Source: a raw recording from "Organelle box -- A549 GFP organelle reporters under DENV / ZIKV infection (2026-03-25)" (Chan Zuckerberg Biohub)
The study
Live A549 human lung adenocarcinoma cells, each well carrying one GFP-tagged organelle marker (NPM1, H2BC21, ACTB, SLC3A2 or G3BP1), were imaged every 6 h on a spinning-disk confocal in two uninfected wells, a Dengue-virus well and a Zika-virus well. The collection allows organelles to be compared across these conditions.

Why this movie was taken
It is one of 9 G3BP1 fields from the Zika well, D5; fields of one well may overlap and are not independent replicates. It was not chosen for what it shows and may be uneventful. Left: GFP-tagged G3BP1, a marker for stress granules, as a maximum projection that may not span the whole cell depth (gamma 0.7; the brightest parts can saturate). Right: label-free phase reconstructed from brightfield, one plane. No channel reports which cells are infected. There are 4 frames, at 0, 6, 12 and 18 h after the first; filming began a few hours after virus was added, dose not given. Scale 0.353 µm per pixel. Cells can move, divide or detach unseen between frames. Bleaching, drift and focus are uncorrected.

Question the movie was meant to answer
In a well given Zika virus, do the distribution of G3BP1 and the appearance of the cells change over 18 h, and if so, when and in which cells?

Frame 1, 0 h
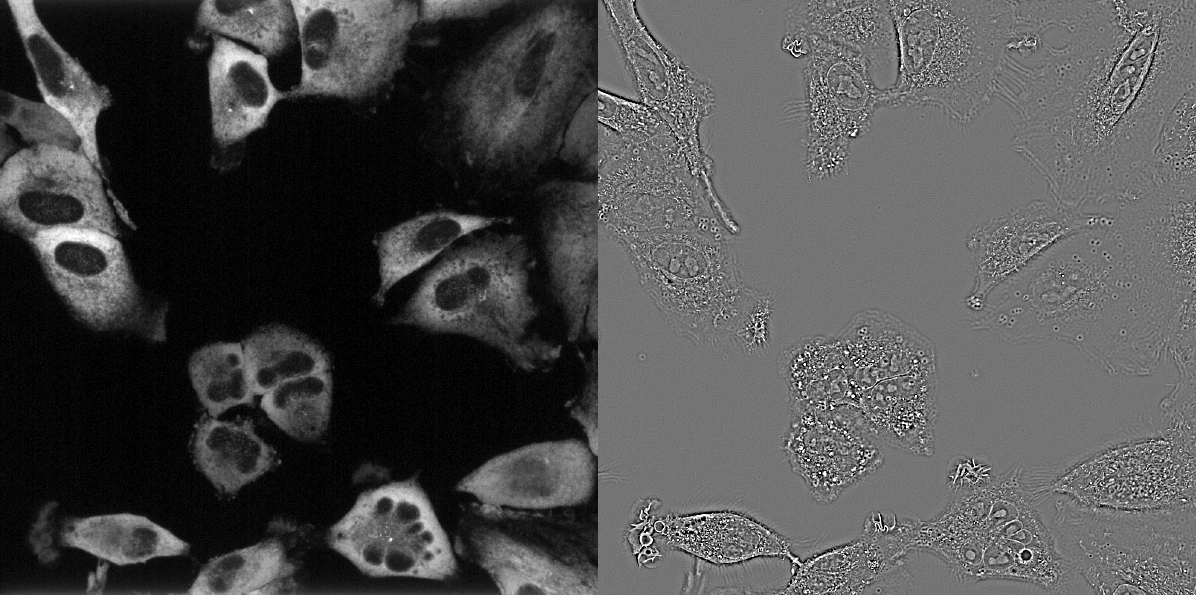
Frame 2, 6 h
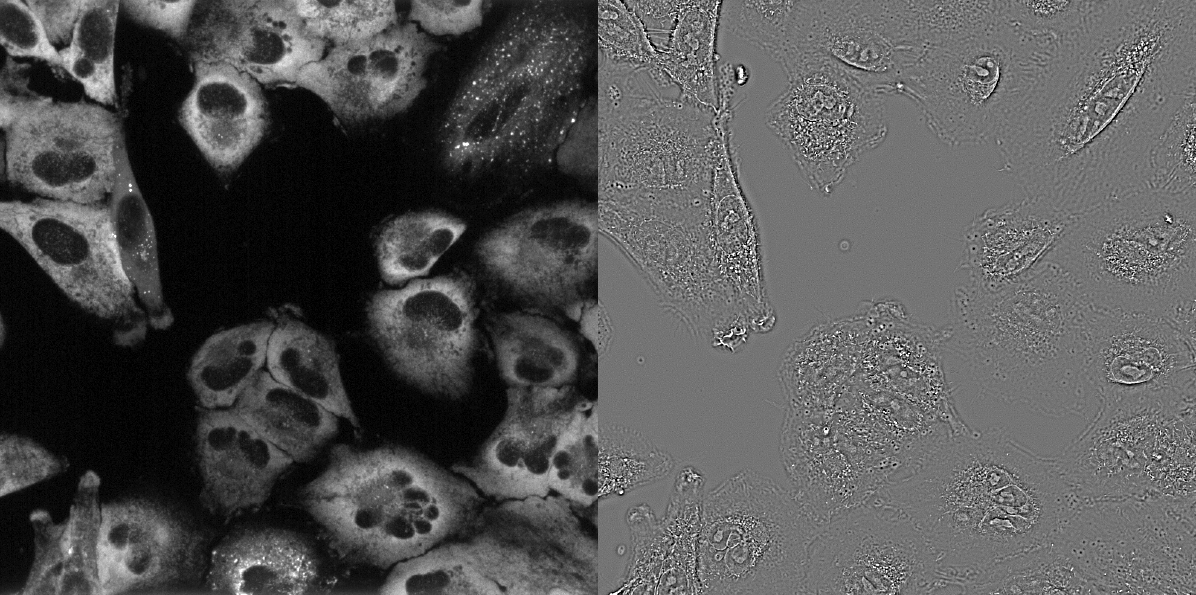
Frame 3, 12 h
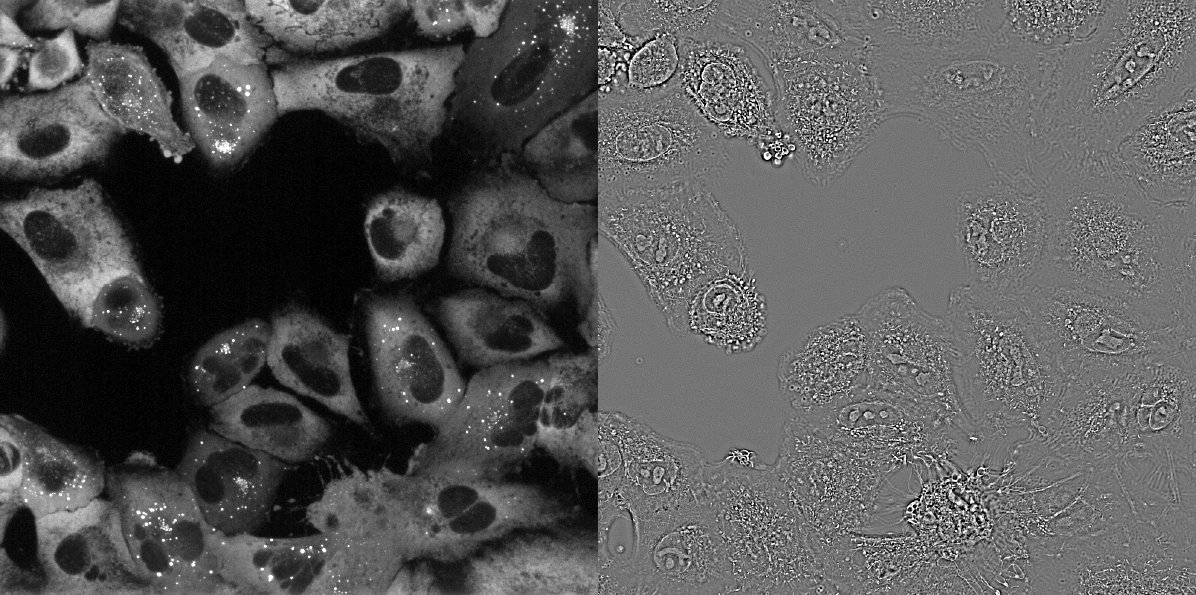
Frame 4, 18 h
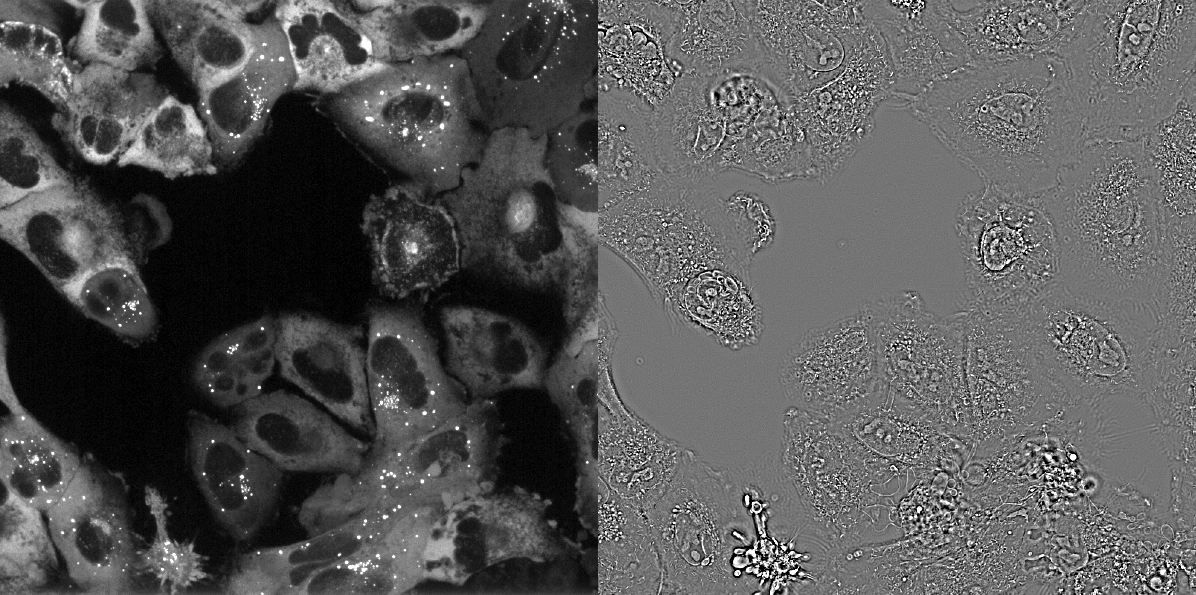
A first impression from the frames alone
Dying cell loses diffuse G3BP1 but keeps a bright core, specks and rim. Seen: at 12 h this granule-free cell has an indented nucleus with a smooth grey zone in the notch. At 18 h the apparent same cell has a dark, hollow cytoplasm with a bright central body, fine specks and a ragged bright edge. Known: soluble cytosolic protein escapes when the plasma membrane fails, while bound or insoluble protein stays. Inference: the cell may have performed a natural extraction, showing that some G3BP1 is anchored in a central body, perhaps the former notch zone. The specks could be pre-existing bound material or could form during death.

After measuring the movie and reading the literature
One emptied cell keeps a bright G3BP1 body
In a well given Zika virus, one cell lost most of its evenly spread G3BP1 protein between two frames six hours apart, while a bright body beside the nucleus, fine specks and a ragged edge remained; similar bodies occur in other, unemptied cells of the virus wells, so the body itself needs no cell death.

When a cell's membrane fails, dissolved protein leaves and bound protein stays. The first reader proposed that one cell here revealed an anchored pool of G3BP1 in this way. The tests that would decide this are missing: there is no membrane dye, no viral marker, no frame between 12 and 18 h, and no emptied uninfected cell. What follows rests on one cell.

The event is in the pixels. The same cell, by position, neighbours and a concave nucleus, is bright at 12 h and largely hollow at 18 h. Its median falls from 0.212 to 0.084 while the rest of the field goes from 0.171 to 0.151. A core of 0.73 remains in the nuclear notch, beside rather than on the nucleus, with specks and a ragged edge. The emptying is uneven (patches 0.035 to 0.178), the outline has grown, and summed projection signal falls only 15%; the retained fraction is unknown. The projection could misplace the core or exaggerate it but could not produce the diffuse loss.

The interpretation is only partly supported. The notch zone at 12 h was dimmer than the cytoplasm (0.215 against 0.285), so the core is not simply that zone unmasked: G3BP1 gathered there in the unseen interval, before, during or after death. That it can gather without emptying is suggested by other cells. After a uniform screen and unblinded sorting, compact bodies were found in about 7 cells of a Dengue field and about 4 of two Zika fields, and in 0 of 14 hits in two uninfected fields. With one well per virus, this is an association only. The right-hand neighbour's zone brightens from 0.30 to 0.57, but its cytoplasm dims too, which fits redistribution as well as early leakage.

I favour a body formed first and lysis afterwards (55%), with aggregation at death the main rival (25%). No second emptied cell with a core was recognised in five other movies, by eye.

The record has no paper. The setting is largely known. Nearest is PMC6613768: G3BP1 colocalises with Zika replication sites in Huh7 cells. Zika vesicles gather on one side of the nucleus in A549 (PMC13288479), and perinuclear ER compartments measure 50-300 µm² (PMC10754076). What is left is a single live cell whose G3BP1 body outlasted its diffuse G3BP1. Digitonin on body-bearing cells, with dye, dsRNA stain and lysed uninfected cells, would test whether binding explains it.

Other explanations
1. Condensation or aggregation during or after death, about 25%. For: 12 h zone not enriched, more bright specks at 18 h. Against: bodies in unemptied cells.
2. G3BP1 moved from cytosol into the body with little leakage, the cell flattening as it died, about 10%. For: summed signal falls only 15%; the neighbour dims while its body brightens. Against: cytoplasm falls to near nuclear level, ragged edge, disrupted phase.
3. Debris, collapsed ER, autofluorescence or overlying material, about 7%. For: maximum projection, single-plane phase, no second colour. Against: position in the notch.
4. Wrong cell or focus, about 3%. Against: position, neighbours, nuclear shape, sharp rim.
5. Bleaching or display, below 1%. 
Raw-data handling: a maximum projection can place material from above or below in the notch and exaggerate small bright objects against an emptied cell; gamma was inverted, and saturation (6 pixels) only caps the core. Projection cannot create the loss of diffuse signal, but can affect the core's apparent position and contrast.

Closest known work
Nearest opened: PMC6613768. In Huh7 cells G3BP1 is diffuse in mock and colocalises strongly with dsRNA/NS5 in Zika infection; its Fig. 5C caption describes a blot including G3BP1 on isolated replication complexes. Same: G3BP1 at replication sites. Differs: fixed cells, no dying cell.
PMC13288479 (opened): Zika replication vesicles cluster on one side of the nucleus in A549, aggresome-like, in a vimentin cage. Same cell line and place; the G3BP1 passages read concern stress granules in West Nile infection.
PMC10754076 (opened): Zika perinuclear ER compartments of 50-300 µm²; the halo (131 µm²) fits, the core (17 µm²) does not.
PMC5531678 (opened): cites JEV capsid sequestering G3BP1 perinuclearly; reports TIAR redistribution in Zika.
PMC10830107 (opened): G3BP1 excluded from the SARS-CoV-2 replication organelle, so enrichment is not universal.
Stress-granule cores surviving lysis (Jain 2016) and JEV core/Caprin-1 (Katoh 2013): recalled only; the ids tried were not available.
Left as new: one live cell in which a G3BP1 body outlasts loss of diffuse G3BP1.

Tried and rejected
Three screens for bright bodies. The first two fired on ordinary cytoplasm in every condition. The third found the target and the known bodies but also false hits, so raw hit counts are not used; its hits in the uninfected, Dengue, ZIKV_6 and ZIKV_4 movies were sorted by eye, not blinded. It is tuned to objects of 12-90 µm² and ignores the small bright dots of uninfected cells. Hollow-cell screen: hit the target but also many thin or granular cells, uninfected included; only crops from main and Zika movies were displayed, so the uninfected and Dengue movies were judged from whole frames. A check returned nothing. Summed projection intensity rejected as a protein total. A shrunken ZIKV_6 cell at 12 h (x 283, y 97) has a saturated body, specks and rim but no demonstrated emptying; not counted.

